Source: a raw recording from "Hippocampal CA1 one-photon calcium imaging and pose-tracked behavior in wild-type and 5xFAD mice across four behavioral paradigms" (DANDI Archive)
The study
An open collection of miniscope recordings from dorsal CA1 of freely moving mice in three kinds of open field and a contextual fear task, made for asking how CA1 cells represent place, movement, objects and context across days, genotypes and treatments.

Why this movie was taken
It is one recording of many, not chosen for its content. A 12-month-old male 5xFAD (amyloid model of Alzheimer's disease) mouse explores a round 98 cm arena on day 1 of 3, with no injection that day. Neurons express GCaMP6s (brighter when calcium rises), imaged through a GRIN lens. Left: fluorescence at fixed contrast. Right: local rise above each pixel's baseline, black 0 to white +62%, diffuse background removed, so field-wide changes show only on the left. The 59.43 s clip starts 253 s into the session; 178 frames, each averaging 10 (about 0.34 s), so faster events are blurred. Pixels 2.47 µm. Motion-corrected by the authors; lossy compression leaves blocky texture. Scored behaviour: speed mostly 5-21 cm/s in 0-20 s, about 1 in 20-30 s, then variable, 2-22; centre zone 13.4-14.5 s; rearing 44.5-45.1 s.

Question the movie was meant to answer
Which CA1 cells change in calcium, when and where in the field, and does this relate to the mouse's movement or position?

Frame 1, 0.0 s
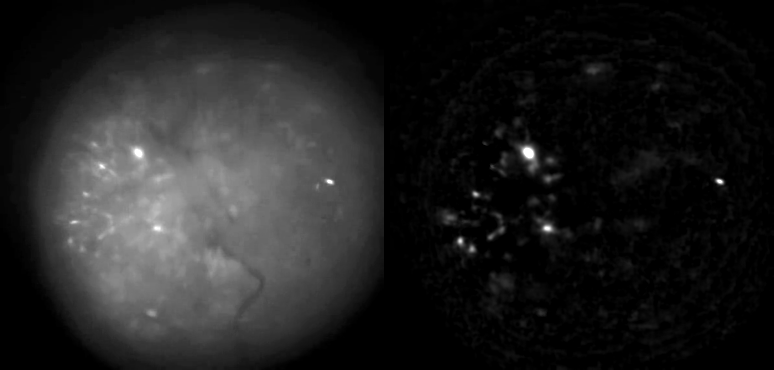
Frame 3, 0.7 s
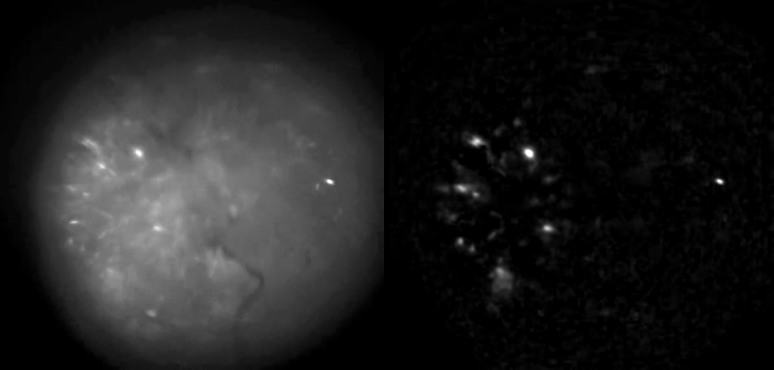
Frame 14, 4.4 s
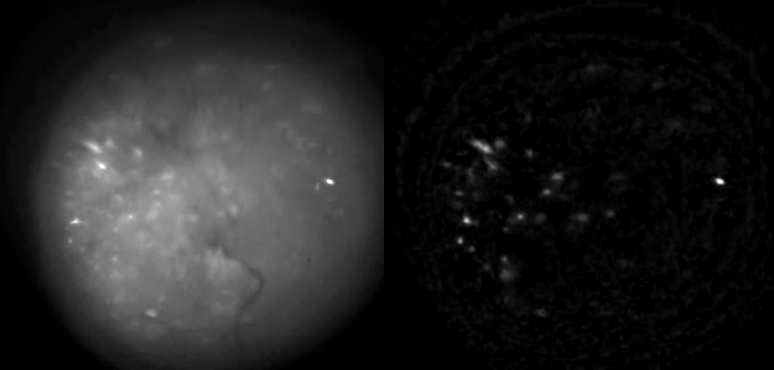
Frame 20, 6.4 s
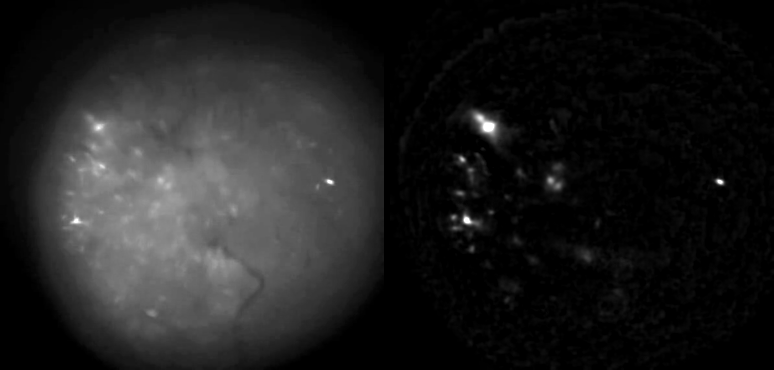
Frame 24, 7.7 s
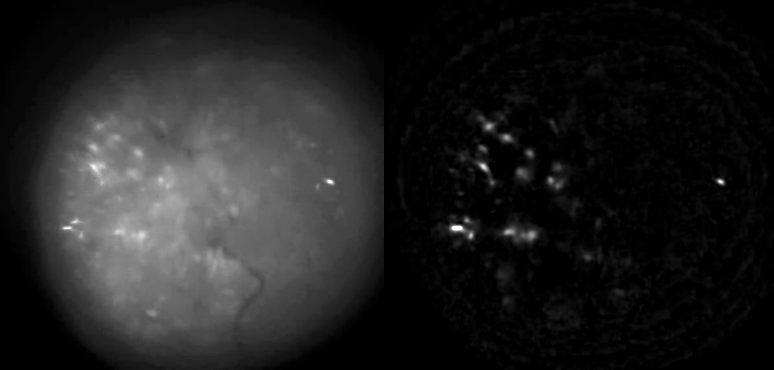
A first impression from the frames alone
The ensemble that opens the clip returns at about 55.5 s, at roughly four times the running speed. Seen: at 0.0-0.7 s the inner bright cell, a smaller cell below it, three compact edge sites and a broad low patch are raised. At 55.4-55.7 s sources in matching relative positions are raised again: the same inner cell, a lower partner, three edge sites and the low patch, now resolved into strands. The notes recognised only the inner cell as a repeat, not the set. At 49.0 s the inner cell fires strongly without this lower partner, so the set is not simply whatever accompanies that cell. From the notes, the mouse was by the wall both times but averaged about 5 cm/s at the start and about 22 cm/s near 54-56 s. Inference: a set that repeats across such different speeds is hard to explain by speed and fits a revisited wall sector. I matched positions by eye, and dense sources make some chance overlap likely.

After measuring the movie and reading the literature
A brain-cell activity pattern returns 55 seconds later
About two thirds of the hippocampal cells active when the clip starts are active together again 55 seconds later in one Alzheimer's-model mouse; a return to the same place is the likeliest reason, but the mouse's position was not available to test it.

What could not be tested comes first. The reader's explanation, a revisited wall sector, needs head position and heading at the two moments; neither came with the clip. The nearest substitute, whether matching moments share an arena zone, came out at chance: 5 of 8 distinct strong recurrences, p=0.47.

What is seen is sound. The inner cell, its lower partner, three edge sites and the low patch are bright in the first second and bright again at about 56 s, at the same pixels, in processed and raw panels. Of 20 automatically picked sources active at the start, 13 are active again, where 4.6 are expected; the repeat is therefore partial. Near 49 s the inner cell fires without the others. With the question fixed on the opening, the match (r=0.75) beats shifted traces, shifted groups of co-active cells, and shifts after removal of speed, movement, zone and mean activity. Judged as the best of all possible frame pairs it is not exceptional (r below the 95% limit; shared count p=0.60; covariance p=0.047). Image motion, focus and duplicated frames are excluded. Ten-frame averaging could merge neighbouring events but could not make a set return 55 s later.

The cause is inferred. In CA1, cells that fire together at a place are expected to do so on return (established knowledge). Consistent with this, other wall periods between 5 and 52 s and four other fast bins do not bring the pattern back (at most 0.31), so neither the wall alone nor speed alone explains it. On day 2, under MK-801, the same mouse shows one clearly forward and one clearly backward recurrence out of five, as retraced paths would give. The failed zone test, the lack of order in the reported event itself and the lack of coordinates lower my confidence: about 60% for a place revisit, 20% for heading or a stereotyped turn, 12% for an assembly not tied to place.

Two details of the reader's account need trimming. The speed contrast is about three- to four-fold and rests on 2-s averages. Being 'by the wall' both times says little.

The recurrence was found in one mouse on two days. None of four other mice showed it, but one hardly moved, two were slow, and whether the running one revisited a place is unknown, so nothing follows about genotype or drug.

The record says position and selectivity data are deposited but does not describe this event; no source paper was found. The nearest paper opened, PMC8775446, showed that CA1 population similarity recovers the layout of a track in young wild-type mice. What remains here is one more likely case, in an older amyloid-model mouse. The deposited pose track could settle it directly.

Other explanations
1. Heading, posture or a stereotyped wall turn: about 20%. Not testable here. Five of the 8 strong recurrences only match in zone at chance level, which leaves more room for it.
2. Reactivation of an assembly not tied to place (internal sequence or spontaneous co-activation): about 12%. For: the zone test failed. Against: one clear backward recurrence on day 2 (1 of 5), and both times are during movement.
3. Speed, acceleration or arousal: about 4%. Against: survives regression; 4 of 4 other fast bins do not match (maximum 0.31).
4. Chance overlap: about 3%. Against: three anchored nulls. For: the all-pairs shared-count test was not significant (p=0.60) and the covariance test only just so.
5. Motion, focus, duplication or display: about 1% (left panel). A directional place field is a subtype of the best explanation. Light spill from the one inner cell is rejected: removing it leaves r unchanged, and it fires alone near frame 147.
Projection, averaging, excerpting: averaging 10 frames can merge events within 0.34 s and so make members look simultaneous, but cannot create the same set 55 s later. The per-clip 30th-percentile baseline changes display height; the raw left panel shows the same rises. One-photon projection mixes depths, so some 'sources', above all the low patch, may be mixtures. Excerpting hides the onset, and other visits in the 12-min session were not seen.

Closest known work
PMC8775446 (opened, passages), the nearest: miniscope CA1, AAV-DJ-CAG-GCaMP6s among other sensors, freely moving mice; place cells fire on repeated visits, and population similarity alone recovers the geometry of a circular track. Same: recurrence of population vectors with revisits. Differs: C57Bl/6J mice 2-3 months old, O-shaped track, position measured. Left as new here: only one further example, in a 12-month 5xFAD mouse, without position.
PMC13558906 (opened, passages): two-photon CA1 in head-fixed 5xFAD; young mice keep global spatial information with impaired task-related coding; cites unreliable open-field coding at 4-5 months in 5xFAD. No such single-clip recurrence in the passages read.
PMC9744181 (opened, passages): CA1 miniscope in open field, single cells sensitive to centre or mobility, not ensembles.
PMC12405281 (opened, passages): 5xFAD miniscope, fear conditioning; no place-ensemble recurrence in the passages read.
PMC12933062, PMC11592077: abstract openings only.

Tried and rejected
Results against my reading: zone agreement of distinct recurrences 5 of 8, p=0.47; top-1% zone test p=0.375; all-pairs tests r 0.75 v 0.80, shared count p=0.60, covariance only p=0.047; 0 of 4 other mice, including the running 5xFAD mouse F08, whose zone test was also not significant (p=0.163; F37 p=0.794); peak order of 9 sources between visits rho -0.35, p=0.35, and no ordered ridge in the reported event; 142/176 changes zone label (wall/wall in a check, middle/wall), so border pairs are unreliable; the partial set at 5 s.
Cross-day: opening pattern matches day 2 at r=0.53, 3 of 59 day-1 templates higher (median 0.38); suggestive only.
Failed runs: undefined values in three movies from border noise, fixed; one script returned nothing and was split.
My first draft gave three of four strongest other recurrences as same-zone support; dropped, since the full count is at chance.

